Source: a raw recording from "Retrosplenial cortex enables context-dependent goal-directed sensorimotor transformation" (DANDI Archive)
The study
Thirsty head-fixed mice learn to lick for water within 1 s of a 3 ms single-whisker deflection, but only while one of two background noises plays (alternating every 20 trials). Licking after a tone is always rewarded. It asks how context changes the flow of cortical activity from sensation to movement.

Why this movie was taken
It is one of many imaging recordings, not chosen for what it shows. Awake mouse RD044, GCaMP6f in layer 2/3 excitatory neurons (line inferred). Widefield fluorescence through the skull, left dorsal cortex; no single cells resolved. One grey panel of dF/F: brighter means more population calcium, but blood volume and movement also alter it. Each pixel's 25th percentile is subtracted; black -2.8%, white +6.1%. No haemodynamic, motion or bleaching correction. Anterior right, lateral up, midline at bottom; top right corner is outside the brain. 0 to 29.85 s, 200 frames, each averaging 15 raw frames (0.15 s). Pixels 27.8 µm. Events: 2.9 s whisker deflection, brown noise (unrewarded), first lick ~3.2 s, no water; 14.0 s deflection, pink noise (rewarded), first lick ~14.4 s, water; 27.2 s no-stimulus trial, no lick response. Other movements unlisted. Approximate atlas positions (% from left, top): whisker S1 (36,42), whisker S2 (34,26), auditory (26,18), tongue/jaw S1 (61,41), tongue/jaw M1 (74,52), anterolateral motor (80,66), whisker M1/M2 (70,81), retrosplenial (43,90).

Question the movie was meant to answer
Does cortical brightness change around the whisker deflections, licks and no-stimulus trial, where and when, and does it differ between the two noise contexts?

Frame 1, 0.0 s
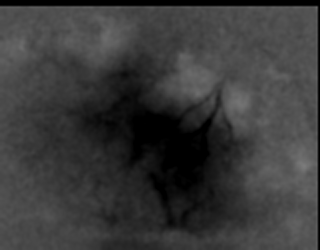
In this mouse's left dorsal cortex, layer 2/3 excitatory neurons carry GCaMP6f, so each point reports pooled calcium from many cell bodies and their processes, mixed with light absorption by blood. In rodents generally, a whisker deflection reaches whisker S1 through the thalamus within about 10 ms, then whisker S2 and whisker motor cortex. Licking engages tongue/jaw areas, and the movement itself returns sensory signals. The experiment probes whether the background noise, which tells the mouse if a deflection is worth licking for, changes that flow from sensation to action. Because this mouse will lick after both deflections, any difference between contexts will be hard to separate from licking and, on the rewarded trial, water.

Now, 2.9 s before the first deflection, the cortex is already uneven. Whisker S1 is dim, with no focal activation, while patches around tongue/jaw S1 and M1 are modestly brighter. Cortex medial to tongue/jaw S1, probably including limb areas, is far below its baseline. Sharp, branching surface vessels converge on this trough, so increased blood volume, perhaps after an earlier movement, probably contributes; reduced neuronal activity or brain motion could too. Later brightening there may therefore partly be vascular recovery.

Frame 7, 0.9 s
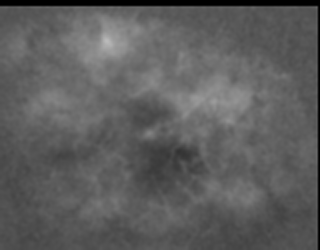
Two seconds before any stimulus, the cortex runs through its own sequence of activity. Lateral cortex spanning the auditory area and whisker S2 brightens first, climbing within 0.3 s, holding until about 0.6 s, then shrinking to a small focus. Meanwhile the early tongue/jaw glow fades, and a new band along lateral tongue/jaw S1 and into M1 rises at 0.6-0.8 s, before brightening becomes diffuse, with a faint patch near whisker M1/M2. These rapid, regional rises are compatible with GCaMP6f reporting neuronal bursts. The likely sources are spontaneous activity or an unlisted orofacial movement; an unlisted sound could contribute to the first. The order does not show that one area drove the next.

The medial trough deepens at first, then largely fills between 0.3 and 0.9 s, while its dark vessels fade and some turn faintly bright. That supports a blood-volume or motion component, although renewed neuronal activity may add to it. Swings this large set a demanding baseline for the coming whisker response.

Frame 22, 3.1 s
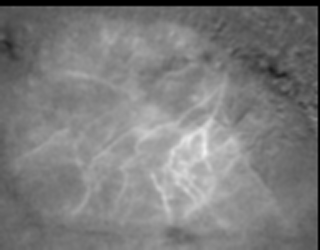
The mouse has just received the unrewarded deflection and is reaching its first lick, and brightness has jumped across most of the cortex, but whisker S1 shows no focal response. A patch just anterior and medial to its approximate site was already bright at 2.7 s, before the stimulus. Widespread layer 2/3 activity from sensation and preparation to lick may contribute. However, paired bright and dark edges at the anterolateral margin show tissue shift, so the mouse was probably already moving. GFP mice in the same dataset, whose label cannot report calcium, also brighten broadly around their licks, so this widespread rise cannot all be neuronal.

Before the stimulus, activity-like patches rose and faded: posterior and medial cortex, including near retrosplenial, at 1.2 s, then tongue/jaw cortex and whisker M1/M2 at 1.7 s.

The medial vessels instead brightened gradually to about 2.4 s and stayed bright, while the margin showed no shift, so less blood was probably absorbing light as earlier dilation reversed. The last of the medial trough lifted soon after 0.9 s.

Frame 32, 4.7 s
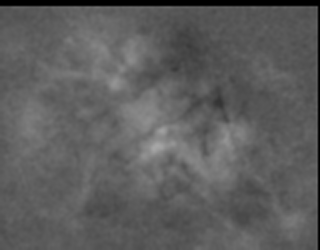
After its first lick, the mouse strongly recruits cortex medial to tongue/jaw S1, probably limb sensory and motor areas, while whisker S1 still shows no comparable focus. A compact core stands out by 3.3 s, about 0.1 s after the lick, its peak moves posteromedially by 3.6-3.8 s, and it breaks into several bright patches by 3.9 s. Pooled neuronal calcium during whole-body movement with licking is a plausible source, although limb movement was not recorded; GFP mice also brighten over medial cortex when they lick, but less strongly and without so sharp a core. Whisker S2 brightens from 3.6 s and peaks near 3.9 s, probably too late to be the direct deflection response; self-generated whisker or facial movement could drive it. An anteromedial frontal spot, farther forward than whisker M1/M2, outlasts the main peak, remaining distinct at 4.3 s. GFP mice show similar lingering spots there after licking, so it may be vascular or displaced tissue, not neuronal.

Most of the glow collapses between 3.9 and 4.3 s as the edge texture fades. The bright vessels instead dim evenly from about 3.3 s and turn dark near 4.4 s, which fits arterioles gradually dilating and filling after the activity better than a brain shift.

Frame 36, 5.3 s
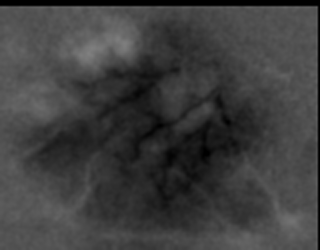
The medial cortex that was so active around the licks now falls well below baseline, probably as more blood fills it and absorbs light while neuronal calcium decays. The few anterior vessels that were dark at 4.7 s have become a sharp, branching network, supporting the blood-volume reading. Most of the broad dimming comes after 5.0 s, about 1.5 s after the main glow, a typical delay for activity-driven dilation in rodent cortex. GFP mice show the same sequence after licking, with dark branches first and a merged trough about 2 s after the lick, so blood alone can make it. The anterolateral margin shows no shift texture at this time, which leaves falling activity, not movement, as the likely addition.

Some regions briefly run against this trend. Cortex just behind tongue/jaw S1 peaks at 5.0 s, then a strip along its medial side at 5.1 s, so local layer 2/3 bursts probably continue, although the strip lies between two dark vessels that make it stand out. Lateral cortex spanning the auditory area and whisker S2 forms a bright focus by 5.3 s, without a listed event. Lateral brightening with a deepening medial trough also occurred before the deflection, so this pairing need not be stimulus-related. Whisker S1 lies within the dark zone, where weak activity could be masked.

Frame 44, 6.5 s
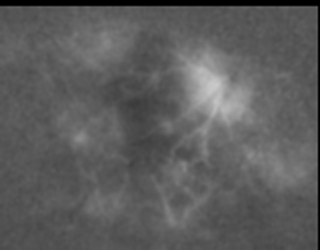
Layer 2/3 cortex along the anterolateral edge of tongue/jaw S1 switches from suppressed to strongly active, probably as the mouse licks again or moves its jaw, although no such movement is listed. A two-lobed focus is absent at 6.0 s, clear by 6.3 s and brighter at 6.5 s, when a weaker band near anterolateral motor cortex joins it. This sharp, regional rise fits a GCaMP6f-reported burst, and the later frontal band need not be driven by it.

The trough deepens until about 5.7 s, then lifts broadly by 6.0 s, before the focus appears. Its dark vessels fade and similar branches turn bright by 6.3 s, even beyond the focus. The change is smooth, passing through no contrast near 5.9 s, and the anterolateral margin stays free of shift texture, so arterioles narrowing and blood leaving explain it better than a moving brain. The tissue brightens a little faster than the broad recoveries in GFP mice, so renewed neuronal activity may help it along.

A small spot posteromedial to whisker S1 appears by 5.7 s and persists, probably separate local activity. Whisker S1 stays comparatively dim.

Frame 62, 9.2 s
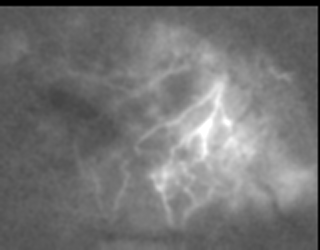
Lateral orofacial cortex is active in two separate episodes with no listed event, probably spontaneous or driven by unrecorded jaw or facial movement. The first focus moves posterolaterally from the edge of tongue/jaw S1 by 6.9 s and is gone by 7.4 s. Cortex near that second position lights up again by 8.7 s, with a frontal band near anterolateral motor cortex. By 9.2 s the lateral focus has faded, while activity-like brightness has strengthened and spread through frontal cortex and medial to tongue/jaw M1. Such reorganisation within half a second fits shifting layer 2/3 bursts, but this order does not establish transmission.

The medial vessels behave differently: they stay bright between the bursts, then intensify from 8.7 s. With no shift texture at the margin for most of this time, that persistence suggests vessels holding less blood, so the brightness around them cannot all be read as calcium. A dark patch forms between whisker S1 and tongue/jaw S1, deepest near 8.3 s and gone by about 8.9 s; a fainter one then lies behind whisker S1, which still shows no focus. The small spot posteromedial to whisker S1 fades at 6.9 s, but cortex at that place flares again at 7.2-7.4 s and 8.1-8.7 s, so it is a recurring local source of activity.

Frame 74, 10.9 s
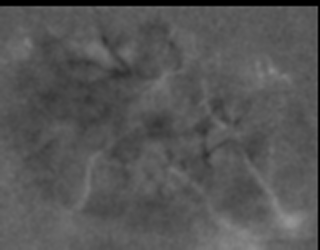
The cortex repeats much of its post-lick pattern with no deflection or listed lick, so that earlier pattern probably reflects movement more than the whisker stimulus. The frontal activity fades by 9.4 s, then cortex medial to tongue/jaw S1, probably forelimb areas, surges from 9.6 s, just as tissue-shift texture appears at the anterolateral margin. Its peak shifts posteromedially by 10.4 s, perhaps into hindlimb cortex, and weakens by 10.7 s. This is compatible with changing layer 2/3 recruitment during a body movement, which the texture supports while also contaminating the signal. Lateral cortex brightens too, settling close to whisker S2 by 10.1-10.4 s, while whisker S1 again lacks a distinct focus.

The bright vessels have been losing contrast since about 9.3 s; by 10.9 s the remaining medial glow is gone and dark branches appear medially and near whisker S2. This continuous slide matches the vessel darkening that follows licking in GFP mice, so arterioles filling with blood, as calcium decays, explain it without a brain shift. Small anteromedial frontal patches stand out at 10.9 s, recalling the spot after the first lick episode. Because such patches also follow licking in GFP mice, they need not be neuronal.

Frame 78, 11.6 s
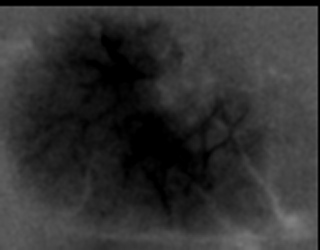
Much of the sensorimotor cortex is probably filling with blood after the recent activity, while its neuronal calcium decays. The dimming grows steadily over 0.6 s, continuing the vessels' own slide from bright to dark: dark branches near whisker S2 and medial to tongue/jaw M1 sharpen by 11.1 s, then the tissue between them darkens. This sequence fits arterioles dilating as the finer bed around them fills. It comes about 1-1.5 s after the 9.8-10.4 s surge, much like the post-lick dimming, and needs no listed stimulus. The deepest trough, medial to tongue/jaw S1, overlaps cortex that had surged; it reaches the black limit, so its true depth is unknown.

Tongue/jaw S1 and the tissue just behind it stay comparatively bright, perhaps from continuing layer 2/3 activity or a smaller blood increase. Frontal and midline cortex also change little, so this is not uniform light loss. Whisker S1 is now inside the trough, 2.4 s before the rewarded deflection, leaving a depressed starting level from which recovery could mimic a response.

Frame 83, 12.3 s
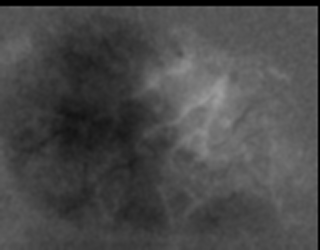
Tongue/jaw S1 probably becomes active again while the blood-related dimming around it lifts, about 1.7 s before the rewarded deflection. Its lateral part brightens from 11.8 s and becomes a clear focus by 12.2 s, which fits a layer 2/3 calcium burst, perhaps from unrecorded jaw movement or spontaneous activity.

The medial trough recovers too, mostly between 11.6 and 12.0 s. Cortex in GFP mice can clear a blood trough about as quickly, so drainage as the arterioles narrow is enough to explain this step. Branches near tongue/jaw S1 that had been dark lose contrast steadily and are bright by 12.3 s, while the anterolateral margin shows no shift texture. The sharp bright branches therefore probably mark vessels with less blood in them, not neuronal activity and not a displaced brain. At the same moment cortex from whisker S1 backward dims slightly again, by about 0.4-0.5%, so regional signals still move in different directions. The anteromedial frontal patches have faded, and whisker S1 remains depressed without a focus.

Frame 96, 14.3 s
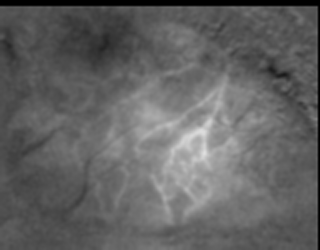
The rewarded deflection has just reached the mouse, and by 14.3 s sensorimotor cortex brightens from tongue/jaw S1 toward whisker M1/M2. Early layer 2/3 responses to touch and lick preparation could contribute. Whisker S1 loses some dimness after 14.0 s but forms no isolated focus; the patch between it and tongue/jaw S1 is mostly older, already clear at 12.9 s. Cortex lateral to whisker S2 stays dim. New paired edges at the anterolateral margin and newly dark posterior vessels show tissue shift, so the mouse is probably already moving into its lick. The unrewarded deflection looked similar, so no context difference is evident yet.

Before this, the posterior trough lifts mostly within 0.3 s, too fast for blood drainage alone. Activity-like patches then appear near tongue/jaw M1 and in posterior cortex, probably visual, and the glow peaks near 13.2 s before fading gradually until the deflection. Spontaneous or movement-related calcium may underlie this, leaving a raised, uneven baseline.

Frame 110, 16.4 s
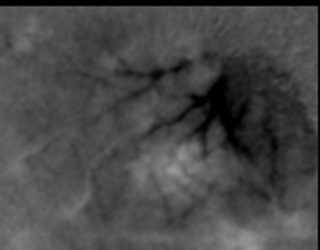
The mouse has licked and drunk, and from its first lick the cortex strongly recruits the area between tongue/jaw S1 and M1, then the neighbouring, probably forelimb, cortex. A core is already rising at 14.4 s and stays intense through 15.3 s, alongside a smaller focus lateral to tongue/jaw S1. By 15.6 s a second peak stands posteromedially, perhaps in hindlimb cortex, with an anteromedial frontal spot of the kind that also follows licking in GFP mice. The unrewarded lick gave a similar progression, so shared movement probably dominates. The intense orofacial core may reflect drinking, but one trial of each cannot establish a reward or context effect. Whisker S2 climbs by about 3% over one second, peaking near 15.0-15.3 s; it looks modest only because it started depressed, and the rise is broad and slow, unlike a direct touch response. Whisker S1 forms no focus.

Between 15.6 and 16.1 s the anterolateral vessel tree turns dark, then its trunk broadens by 16.4 s as frontolateral tissue dims. This gradual growth, about 1.5 s after activity began, favours arteriolar dilation and blood filling. A posterior vessel instead changes from dark to bright, so brain shift still contributes.

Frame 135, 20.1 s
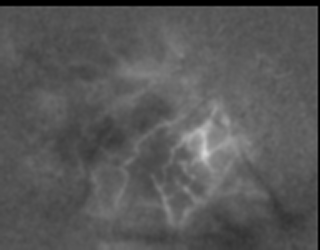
The orofacial cortex that was so active during licking now probably fills with blood, while the body-movement part of the episode continues. The dark vessel tree over tongue/jaw S1 and M1 merges into a solid patch by 17.0 s, about 2 s after that area's intense core. This local match and delay favour activity-driven dilation, although clipping at the black limit hides its depth. Meanwhile the posteromedial, perhaps hindlimb, focus strengthens until 17.6 s, and foci appear at whisker S2 and in posterior cortex. These are too late to be direct deflection responses and more probably reflect continued movement. Frontal cortex along the midline is bright from 16.5 to 17.9 s, but GFP mice show this after licking too.

Activity then winds down. The tissue-shift texture persists to 17.9 s and is gone by 18.0 s, suggesting the mouse becomes stiller. The hindlimb area turns into a trough by 18.9 s, within broader posterolateral dimming, as the earlier orofacial trough clears. Bright branches sharpen steadily from 18.9 to 20.1 s, probably as dilated arterioles return to rest. Brightness is measured from each point's darker quarter of the clip, so bright branches do not show constriction beyond resting calibre. They mark vessels, not neuronal activity.

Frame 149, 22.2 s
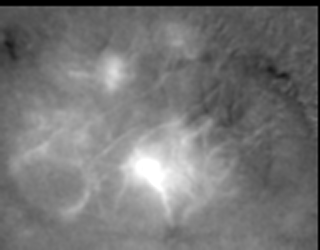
The mouse probably starts another body movement, and layer 2/3 cortex repeats its sequence from likely forelimb to likely hindlimb areas with no listed stimulus or lick. Until 20.9 s it seems still: the posterolateral trough clears while the branches stay sharp and bright without shift texture, which supports vessels holding less blood than during the earlier dilation, probably at or near rest. By 21.1 s, probable forelimb cortex medial to tongue/jaw S1 glows as dark edges appear at the anterolateral margin.

That glow fades by 21.9 s, while strong edge texture returns and a patch lateral to tongue/jaw S1 brightens with it, so displacement may explain that patch. By 22.2 s, a focus in probable hindlimb or trunk cortex reaches the white limit, with a compact focus at whisker S2. Such rapid, regional rises fit population calcium, although shift contaminates them; the limb focus is far sharper than any brightening there in GFP mice. Whisker S1 still has no matching focus, so S2 brightening after either deflection cannot be taken as evidence of touch. This recurrence further favours movement as the main source of the post-lick patterns.

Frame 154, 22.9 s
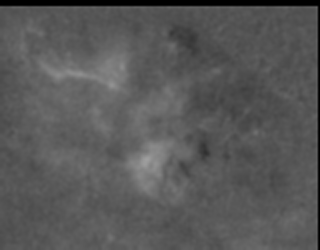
The movement episode appears to end, and calcium in probable hindlimb or trunk cortex decays within about half a second. The intense core shrinks by 22.4 s as neighbouring cortex anterior to it, probably forelimb, brightens; by 22.5 s both form one broad glow, which mostly collapses by 22.6 s and leaves a weak posteromedial remnant. GCaMP6f decays fast enough for this once firing stops, but the anterolateral shift texture also vanishes between 22.4 and 22.5 s, so brain resettling probably contributes.

Small dark spots appear by 22.8 s and sharpen by 22.9 s in the probable forelimb cortex that glowed at 21.1 s. That delay suits early blood filling, although residual shift remains possible.

The S2 patch fades more slowly beside a bright vessel that lengthens posteriorly and outlasts the shift texture. Reduced blood there, or lasting displacement, may prolong the patch, so it need not mean continued firing. Whisker S1 still forms no focus.

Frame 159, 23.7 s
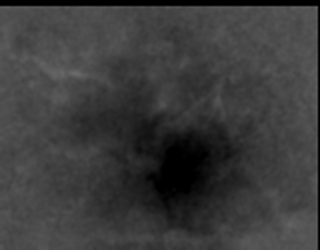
Medial limb cortex probably fills with blood after the movement, as its leftover calcium signal decays. The dark spots in probable forelimb cortex grow into a branching network by 23.3 s, the tissue between the branches dims by 23.6 s, and they merge into a solid trough by 23.7 s. With no shift texture in these frames, this supports dilating arterioles and filling of the finer vessels, as my 22.9 s note suspected. The trough comes about 1.3 s after that cortex last brightened and lies anterior to the posteromedial remnant, which fades by 23.4 s. The fall is steady, roughly 0.4-1% every 0.15 s from 22.9 s until it reaches the black limit, which suits progressive filling and calcium decay; clipping hides the true depth.

The S2 patch broadens briefly at 23.1 s, then fades by 23.4 s while its neighbouring vessel stays bright. This separation makes calcium a likelier source of the patch than I allowed. Whisker S1 is dimmed at the trough's edge by 23.7 s, so a recovery there could later mimic activation.

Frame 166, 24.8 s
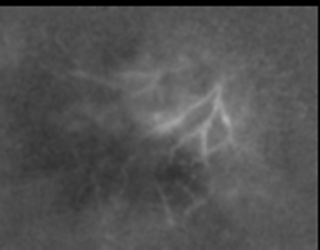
Medial limb cortex begins to recover from its blood-related dimming, while the arteries that probably supply neighbouring orofacial cortex narrow. The trough stays at the black limit until 24.0 s, lifts sharply by 24.3 s, then more slowly. That first step is faster than the broad recoveries seen in GFP mice and comes without shift texture at the margin, so renewed neuronal activity probably adds to blood drainage. The branches over tongue/jaw S1 and M1 instead brighten gradually, from the lateral trunk toward finer medial branches. This resembles the 18.9-20.1 s episode and fits vessels returning toward their usual calibre, although the lifting trough could simply unmask the distal branches.

Layer 2/3 activity probably adds briefer patches. One between whisker and tongue/jaw S1 peaks near 24.3 s; another behind whisker S1, perhaps in visual or parietal cortex, lasts until 24.6 s and is gone by 24.8 s, as diffuse brightening spreads around tongue/jaw cortex. Whisker S1 loses its dimming by 24.3 s without any stimulus, showing how recovery could mimic a response.

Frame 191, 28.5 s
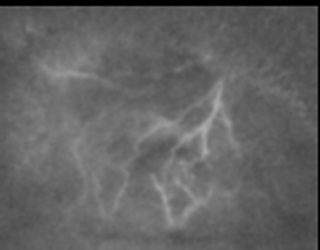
The mouse passes the no-stimulus trial without licking, and its cortex stays in a quiet state of small, local events. For 1.3 s after 27.2 s no sensorimotor surge appears, unlike after either deflection. This fits a link between the surge and licking or other movement, but the absent stimulus could also explain it.

Layer 2/3 activity probably continues in patches. One between whisker and tongue/jaw S1 extends laterally by 25.9 s and fades by 26.7 s. Another, in posterolateral cortex behind whisker S2 and the auditory area, flares along a bright vessel from 27.0 s, peaks within 0.2 s and has largely subsided by 27.3-27.5 s. It began before the trial, so the trial did not trigger it. Cortex just behind and medial to whisker S1 dims by 27.3 s and partly recovers by 27.9 s.

The limb trough lifts mostly by 25.4 s, and medial and posterior branches remain brighter than their surroundings for about three seconds. This persistence makes unmasking alone less likely and favours undilated vessels in a quieter animal, although slight anterolateral shift texture remains.

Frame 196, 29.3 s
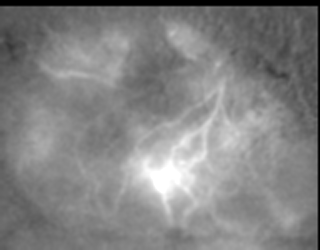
The mouse probably starts another body movement, and layer 2/3 cortex surges again in likely forelimb to hindlimb areas about 1.5 s after the no-stimulus trial began. A patch lateral to tongue/jaw S1 rises at 28.7-28.8 s, in step with the tissue-shift texture building anterolaterally, so displacement may explain it, while probable forelimb cortex begins to glow. A posterior, perhaps visual, focus flares at 28.9 s and fades by 29.3 s. The limb core instead strengthens and moves posteromedially, reaching the white limit by 29.3 s, while frontal orofacial cortex and lateral cortex near whisker S2 brighten more weakly.

The core grows most after the strongest shift texture, at 28.9 s, has subsided. This makes population calcium a better explanation than displacement. Speed alone does not prove it, because medial cortex in moving GFP mice can brighten almost as fast, but the core is more sharply confined than anything in that cortex of the GFP mice. Whisker S1 again has no focus.

My 28.5 s note left the missing stimulus as a possible reason for no surge; this late one shows that neither a deflection nor a listed lick is required, so the similar post-deflection surges cannot demonstrate touch or context coding.

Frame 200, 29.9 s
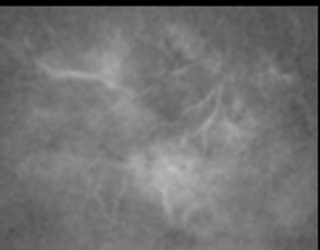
The movement-linked burst subsides, and layer 2/3 calcium in probable limb cortex decays. The core leaves the white limit by 29.4 s and loses most of its excess by 29.6 s, leaving a broad, weak glow; the patch lateral to tongue/jaw S1 collapses with it. GCaMP6f can decay this fast, but the anterolateral edge reversing from dark to bright shows that brain resettling contributes. Cortex near tongue/jaw M1 brightens briefly around 29.7 s, perhaps a last orofacial burst, while a weak patch persists near whisker S2.

The bright branches fade progressively, their medial ends before the lateral trunk, and small dark spots appear in the limb glow by 29.9 s. About 1 s after the surge began, this suits arterioles starting to dilate near the active tissue and then upstream, though shift could mimic it. The recording ends before any trough could confirm this.

Whisker S1 still forms no focus. Brightness changed widely, but mostly with movement and blood volume, so this recording shows no separable context effect.

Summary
In this mouse's dorsal cortex, layer 2/3 excitatory neurons raise calcium when they fire, while vessels dilate and narrow, changing how much light blood absorbs. The cortex was never quiet: patches rose and faded within about half a second before any stimulus (0.2-1.7 s). After the unrewarded deflection and lick, a core rose at 3.3 s and moved through probable limb cortex by 3.9 s. After the rewarded one, a strong orofacial-forelimb core rose (14.4-15.3 s), then a posteromedial, perhaps hindlimb, peak (15.6-17.6 s). Similar surges at 9.6-10.4, 21.1-22.4 and 28.7-29.3 s had no listed deflection or lick, so body movement is their likeliest shared source. Dimming often followed by about 1-2 s, sometimes as dark branches that merged into troughs (10.9-11.6, 15.6-17.0, 22.8-23.7 s), probably activity-driven blood filling; GFP mice, which cannot report calcium, show the same sequence after licking. Vessel contrast rose and fell smoothly and did not follow the shift texture at the brain's edge, so it reflects blood more than brain movement. Some tissue recovered faster than broad recoveries in GFP mice (12.3-12.6, 24.0-24.3 s), probably with renewed activity. The last surge was decaying when the recording ended.

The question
Partly. Brightness changes around both deflections and licks: widespread by 3.1 s and limb-centred at 3.3-3.9 s in brown noise; sensorimotor by 14.3 s and strongest at 14.6-15.6 s in pink noise. GFP mice also brighten broadly around licks, so only the sharper cores are good evidence of calcium. The no-stimulus trial stays quiet for about 1.3 s after 27.2 s, then limb cortex surges at 28.7-29.3 s without a listed lick. Whisker S1 shows no distinct focus after either deflection. In another mouse of the dataset that did not lick, a small focus near whisker S1 is visible within 0.3 s at this same frame averaging, so averaging alone does not explain the absence; movement signals, a dimmed baseline or a weak response could. The rewarded episode has a stronger orofacial core and lasts longer, but drinking differs too, and another recording of this mouse shows a clear orofacial focus around an unrewarded lick. The mouse licked in both contexts, with one trial each, so no context effect can be separated.

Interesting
1. Probable forelimb cortex brightens before posteromedial, perhaps hindlimb, cortex in all five surges (3.3-3.8, 9.6-10.4, 14.4-15.6, 21.1-22.2, 28.8-29.3 s). This could reflect a stereotyped posture change recruiting limb areas in order, or shift. Fairly sure of the order, unsure of the cause. Test with limb video, area mapping and a calcium-insensitive label in the same task.

2. Vessels cycle smoothly between a bright state, held through stiller periods (18.9-20.9, 25-28 s) and about half the clip, and dark branches after movement (4.4-5.7, 11.1, 15.9-18, 22.8-23.7 s). This looks like repeated dilation from rest; brightness is relative to each point's darker quarter, so constriction past rest is not shown. In awake mice, locomotion onset also changes GFP brightness along with vessel diameter (PMC12119086), and the order of dilation varies between cortical arbours (PMC8270975). Fairly sure that blood dominates the vessels. Test with isosbestic or reflectance imaging and two-photon arteriole diameters.

3. Whisker S2 brightens without a whisker S1 focus, including without a deflection (22.2 s), and its patch fades before the neighbouring vessel (23.1-23.4 s). Self-generated whisking or facial movement might drive it. Low to moderate confidence, given approximate areas. Test with whisker tracking, touch-mapped S1 and S2, and haemodynamic correction.

